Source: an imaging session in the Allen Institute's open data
# A motor cortex that waited for the spout it was meant to move

One neuron in this mouse's motor cortex was wired to a water spout. The brighter the cell glowed, the faster the spout slid towards the mouth. The cell was supposed to become active at a tone and fetch the water.

Mostly the order was reversed. The spout crept in while the recorded cells were quiet, pushed by the wired cell's resting glow and by measurement noise. Once it was a little over halfway, the local population broke into a burst lasting several seconds. The wired cell rose with its neighbours, the spout covered the remaining distance, and the mouse licked. Late in the session the bursts often came too late for their own trial, ran on through the pause, and won the next one.

The wired cell showed no sign of learning in these 21 minutes. The session instead suggests how an existing pattern of activity, tied to the approach of water, can earn rewards that look like control.

## The circuit and the task

Layer 2/3 of motor cortex is a recurrent network. It combines sensory and thalamic input and feeds the deeper layers that command movement. A brain-computer interface tests how flexible this network is by making reward depend on one chosen member, the conditioned cell. In a preprint describing this task, mice raised their success rate within tens of trials. The conditioned cell's response roughly doubled by trial 40, while most neighbours changed little (Daie and colleagues, 2026).

Here a four-month-old male was imaged 150 µm deep in primary motor cortex, at the top of layer 2/3. The experimenter picked 33 spots, two of which overlapped enough to count as one, leaving 32 presumed cells. The mouse carried the gene-editing enzyme Cas9, but the records name no edited gene, calcium indicator, cell type or earlier training. Its water had been restricted for nearly seven weeks, so it may well have known the task. Activity is given below as the percentage by which a cell's fluorescence exceeded its resting level.

Each trial began with a tone and allowed 10 s for the spout to travel 7 mm. A lick then released water. After a pause of at least 3 s the spout withdrew and the next trial began. The signal driving the spout followed the conditioned cell by about 40 ms throughout, which confirms both the cell's identity and the timing.

The mouse succeeded on 53 of 101 trials. The link between cell and spout came on after the first trial, and the next 11 trials were easy. The link then went off for about 50 s, spanning four trials, and returned with its gain cut by a third. I divide the remaining 85 hard trials into 44 middle and 41 late ones, at a point where the behaviour visibly changed. All measurements below come from this one session in one mouse.

## The conditioned cell was an ordinary member of a shared burst

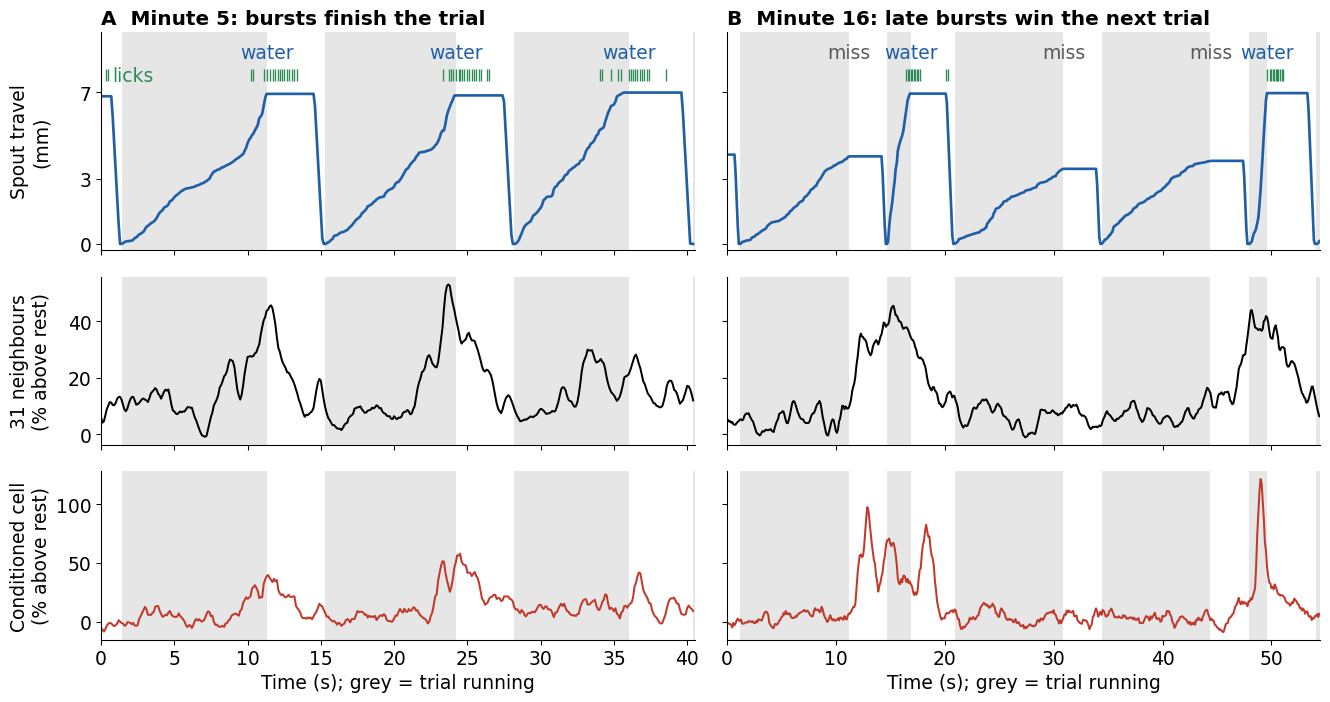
The population alternated between quiet spells and bursts, meaning stretches when the average of the 31 neighbours rose clearly above rest. There were 86 bursts. They lasted a median of 4.8 s and filled a third of the session. During the hard trials, 56 of 64 bursts included licking, with the first lick typically 0.7 s after the burst began.

Cells took part very unequally. Twelve rose by 18 to 54% during bursts, and the conditioned cell, at 18%, was the weakest of those twelve. Sixteen rose by less than 10%. No cell was entirely flat, but such small rises could be light from surrounding axons and dendrites, so half the sample may have had little part in the bursts.

The neighbours predicted 53% of the conditioned cell's fluctuations in held-out stretches of the recording, or 45 to 50% after discounting measured brain movement. The average of eleven weakly responding cells, a rough stand-in for background glow, predicted 28%. Some of what the cell shared with its neighbours is therefore probably optical, but not all of it.

The coupling was there before the task. Seven bursts occurred in the 104 s recorded beforehand. The conditioned cell's correlation with its neighbours' average was 0.63 then, and 0.72 in both the middle and the late trials. Pairs of cells that acted together beforehand also tended to do so during the task (a correlation of 0.59 between the two patterns). The likely mechanism is common input, amplified by local connections, that arrives whenever the mouse rouses itself to act.

## The resting cell moved the spout most of the way

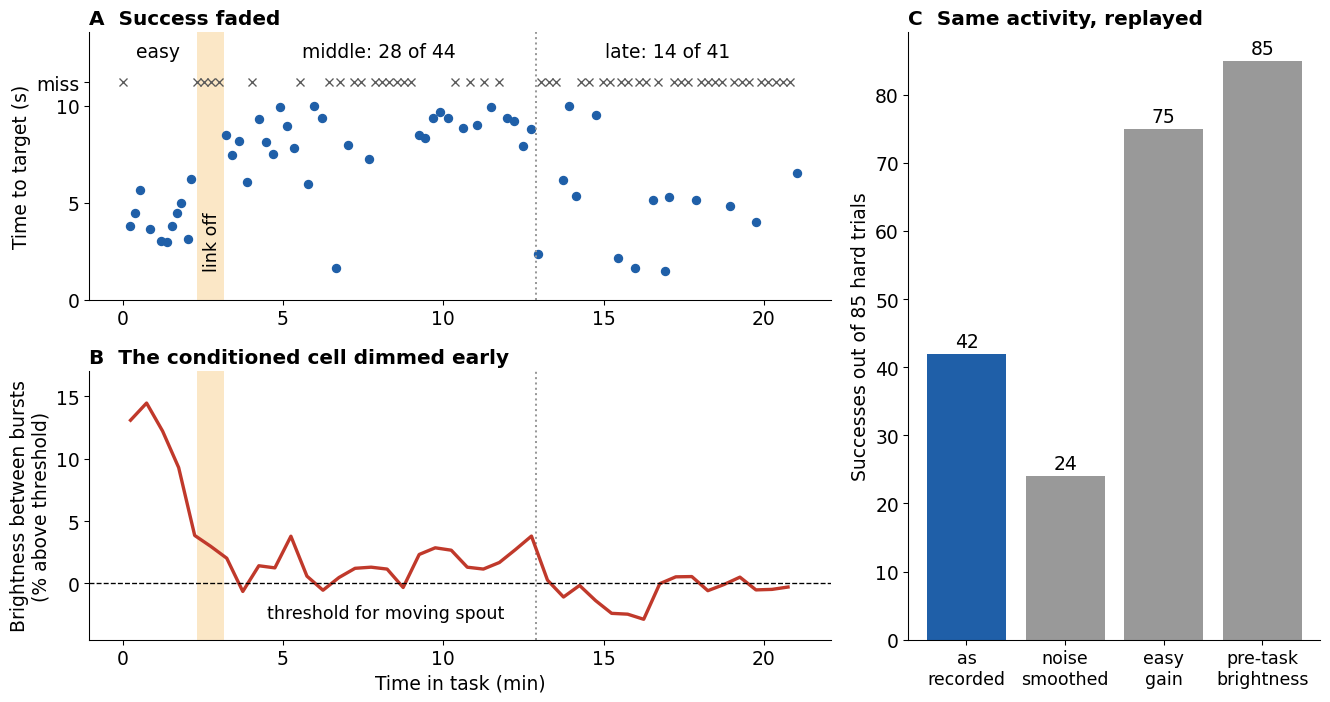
The cell drove the spout whenever its fluorescence passed a threshold, and that threshold lay close to the resting level. Even in quiet spells of the hard trials, about half of all image frames exceeded it. Upward flickers pushed the spout forward, and downward flickers never pulled it back.

The spout therefore crept at about 0.5 mm/s while the population was quiet, against 1.5 to 1.9 mm/s when it was strongly active. A small part of the creep, 0.07 mm/s, continued even with the link off. Success required an average of 0.7 mm/s. Creep alone would bring the spout about 5 mm by the deadline, and 60% of all travel in the hard trials took place outside bursts. Replaying the cell's recorded signal through the task's rule gave 42 successes in 85 hard trials, the same number the mouse achieved. Smoothing away the fast noise left 24.

The cell's resting brightness mattered even more. In the easy trials it sat well above threshold, the spout crept at 1.3 mm/s, and all 11 trials succeeded. The cell dimmed by 12% over the first four minutes, while the median cell dimmed by 8%. In replay, restoring the original gain raised the 42 successes to 75. Restoring only the cell's pre-task brightness, a change of 8%, raised them to all 85.

Replays cannot say how the mouse would have reacted. They do show that the task became hard at least as much through dimming as through the change of gain. Bleaching, a small shift of the tissue, or a real fall in steady firing could each have caused the dimming.

## Bursts followed the spout's approach, and the tone excited no cell

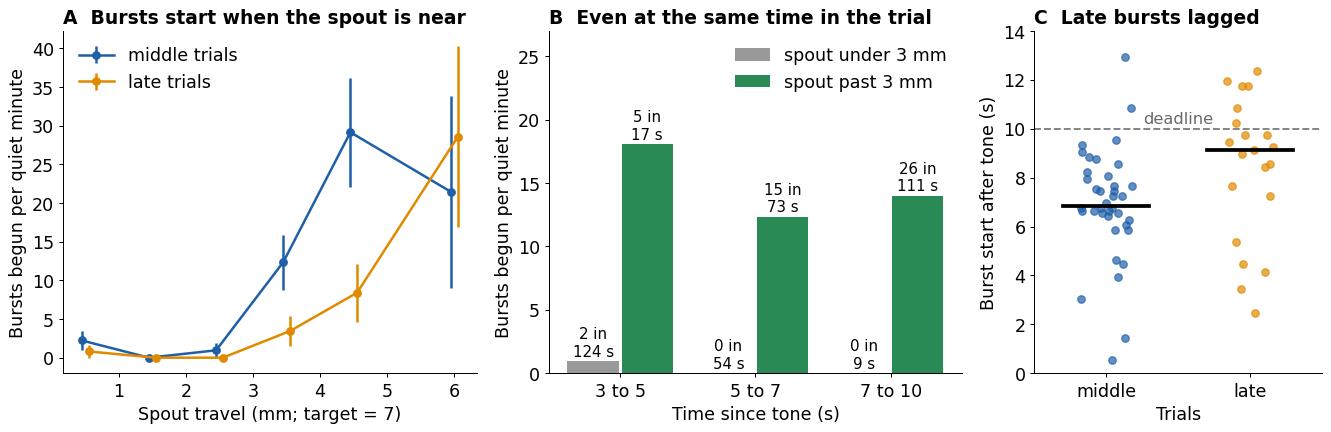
None of the 32 cells rose significantly in the second after the tone. The tone also gave the mouse no advantage. Ten-second windows placed at random, leaving out the pauses spent drinking, held enough drive for success 66% of the time in the middle period and 34% in the late period. The real trials succeeded 64% and 34% of the time. The tone may simply have been a weak cue, since it was set to a 0.1 s buzz at 300 Hz, a pitch that mice hear poorly.

What predicted a burst was the spout's position. While hard trials were running, a quiet population began about one burst per minute with the spout in the first 3 mm of its path, and about 13 per minute beyond that. Position here is taken half a second before the burst, so the burst's own push does not count. The contrast remained after discounting brain movement.

An internal clock is the obvious rival, since the spout draws nearer as time passes. But the spout's speed varied, so near and far can be compared at the same point in a trial. Between 3 and 7 s after the tone, 20 bursts began in 90 s of quiet with the spout past 3 mm, against 2 in 178 s with it farther away. Across the hard trials, position predicted bursts after allowing for elapsed time (p = 0.001). Whether time added anything of its own depended on how bursts were defined and on whether the pauses were counted.

A near spout was not the only way to start a burst. Seven mostly small bursts occurred while the link was off and the spout barely moved, and four of ten in the easy trials began with the spout still far away. The dependence on position is clear only in the hard trials. Even there, bursts were no more frequent overall than before the task, at 3.5 against 4 per minute, so the spout seems to have set their timing more than their number.

The probable mechanism is a loop that runs through the apparatus. The mouse senses the spout, prepares to drink, and recruits this patch of cortex. The conditioned cell then speeds the spout, which strengthens the reason to prepare. In the preprint's version of the task, a pole on the spout reports its position to the whiskers (Daie and colleagues, 2026). Neurons in a more frontal motor area are known to build up activity for seconds as a mouse nears a rewarded place (Chabrol and colleagues, 2019). Whisker contact is my guess for the trigger here, but the whiskers were not tracked.

## Late bursts missed their own trial and won the next

Success fell from 28 of 44 middle trials to 14 of 41 late trials. Yet the successes got faster, from a median of 8.7 s to 5.2 s, and three took only 1.5 to 2.2 s. Taken alone, that speeding would suggest learning.

The spout reached 4 mm at about the same time in both periods, 6.3 and 6.7 s after the tone. The population had become slower to answer it. With the spout past 3 mm, the rate at which bursts began fell from 19 to 8 per minute, and their median start slipped from about 7 s to 9 s after the tone. Half of the late bursts thus started with the deadline imminent or already past.

Bursts could outlast the pause between trials, however. In 12 of the 14 late successes, a burst was already running when the tone sounded. Among late trials that followed a miss, all 9 that inherited a burst succeeded, against 1 of the 18 that did not. The right-hand side of the first figure shows two such trials. The task's rules favoured this. After a success the conditioned cell had to quieten before a new trial could start, but after a miss it did not.

Waning motivation is the likeliest reason for the sluggish bursts. Licks in the 3 s after a success fell from a median of 13 to 9, and one late reward went uncollected. Mice in other tasks drift between engaged and disengaged states that last minutes and track arousal (Hulsey and colleagues, 2024). Against a simple loss of interest, the late bursts were at least as large as the earlier ones. The mouse may instead have begun to anticipate the next trial, although it earned less water that way. In the preprint, activity before the tone predicted faster trials and grew as mice learned.

## Some neighbours changed, but the conditioned cell did not

The conditioned cell averaged 22% above rest during sustained bursts in the middle period, and 22% in the late period. Its activity while trials were running was 7% in the easy, middle and late periods alike. It neither grew nor separated from the group.

Its neighbours did drift. Their average rise grew by about a quarter between the first and last thirds of the bursts, and two cells grew much more. The clearest tripled its response, from 21% to 62%, with no change in its resting brightness, and the other went from 40% to 66%. Both increases survived allowance for brain movement. Several weak responders also gained or lost a few points, but which ones depended on how movement was discounted.

None of these neighbours controlled the spout. A gradual change in posture or in the movements accompanying each burst could explain their drift, as could plasticity. My guess for why the conditioned cell stayed put is that the feedback taught little. The spout advanced whether or not the cell was active, and waiting for it had been rewarded on every easy trial.

## Before rewarded licking, cells entered the burst in an order

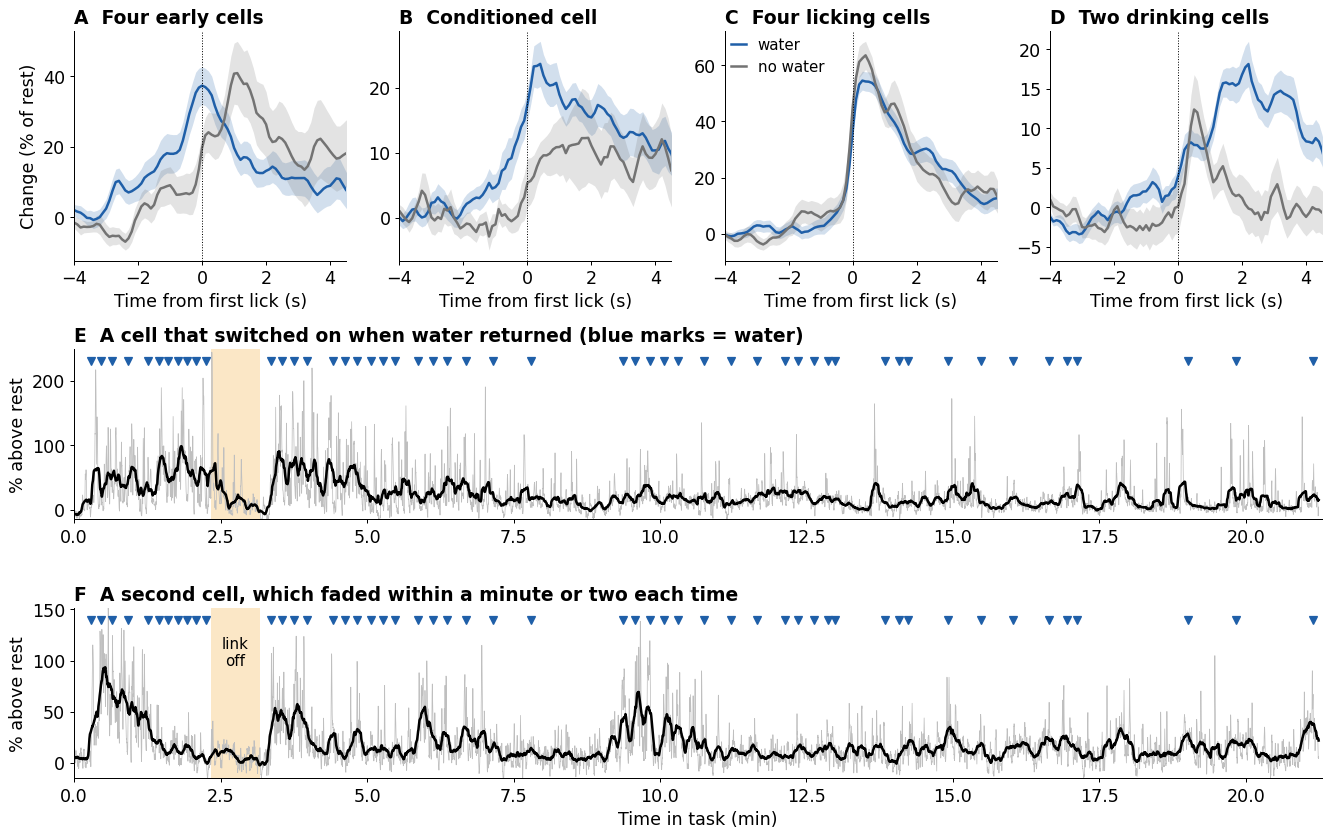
Of 68 licking bouts, 51 brought water and 17 were dry. In the rewarded bouts, four early cells reached half their peak 0.7 s before the tongue first touched the spout. The conditioned cell followed at 0.3 s before contact, and four licking cells rose abruptly at 0.1 s before contact. The early cells led the licking cells in both alternate halves of the bouts, while the conditioned cell's place was less dependable.

Dry bouts did not keep this order. The licking cells rose at the same moment, but the early cells reached half their peak only at contact and peaked a second later, and the conditioned cell did not lead at all. Its lead in rewarded bouts is partly built into the task, because its own activity brought the spout within reach of the tongue.

The licking cells, as a group, were indifferent to water. They rose by 51% in the first second of rewarded bouts and by 56% in dry ones. The conditioned cell rose by 21% and 8%, a difference expected because its activity helped decide which bouts were rewarded. It followed the burst more than the tongue. It rose by 13% in parts of bursts without licking, and by only 4% during licking outside bursts.

Two other cells were most active about 2 s into rewarded bouts, at 15% against 1% in dry bouts. Rewarded bouts also lasted longer, so these cells may follow sustained licking as much as water itself.

Two of the early cells were the most tightly linked pair in the sample, with a correlation of 0.85 during the task and 0.74 before it. Their frame-to-frame noise was independent, so they were not overlapping measurements, though they could be two parts of one neuron. Both fell away as drinking began, from about 50% just before water to 18% a second after it.

My guess is that the early cells accompany the effort to get at the spout, which ends when water comes and carries on when it does not. They may equally be following whisker, jaw or forelimb movements, including licks that fell short.

## Two cells switched on when water returned

Two cells, shown at the bottom of the last figure, worked on a much slower timescale. The first averaged 51% above rest through the opening run of rewards. It fell almost silent within about 20 s of the link going off, although the tones continued. When water returned, it jumped from 1% to 67% over the next half minute, and it stayed active between bursts and licking bouts. It had largely faded by the eighth minute, well before the bursts slowed, and averaged 14% in the late period.

The second cell marked the start of a run of rewards. It rose from 4% to 67% after the session's first water, from 3% to 42% after a gap of 66 s, and from 14% to 41% after a gap of 94 s. These were three of its four largest increases across all 52 rewards. Each time it had fallen to 20% or less about a minute later, even though water kept coming.

The pattern has limits. The first cell rose only from 9% to 24% after the 94 s gap. Neither responded clearly to the rewards that ended three late gaps of 49 to 114 s, and both were sometimes active before the task. The pattern rests on a handful of episodes noticed after the fact, in which sustained licking returned along with the water. My guess is that these cells follow a state of renewed engagement, perhaps set by a neuromodulator or by a posture the mouse holds while it expects more water.

## What remains open

The cells were hand-picked, so their proportions do not describe layer 2/3 as a whole. The estimated focal depth swung back and forth every 6 to 9 s, and measured movement accounted for a median of 11% of each cell's fluctuations, and 40% at worst. Faster movement was not measured, and at least two traces dipped at lick onset in a way that suggests it. The large responses are therefore more trustworthy than the small ones. With no record of pupil, whiskers or limbs to compare, the bursts cannot be divided into anticipation, arousal and movement.

The main interpretation makes a testable prediction. If the spout were moved to 4 mm at random times, independently of the conditioned cell, this population should burst, and the conditioned cell should rise with it.

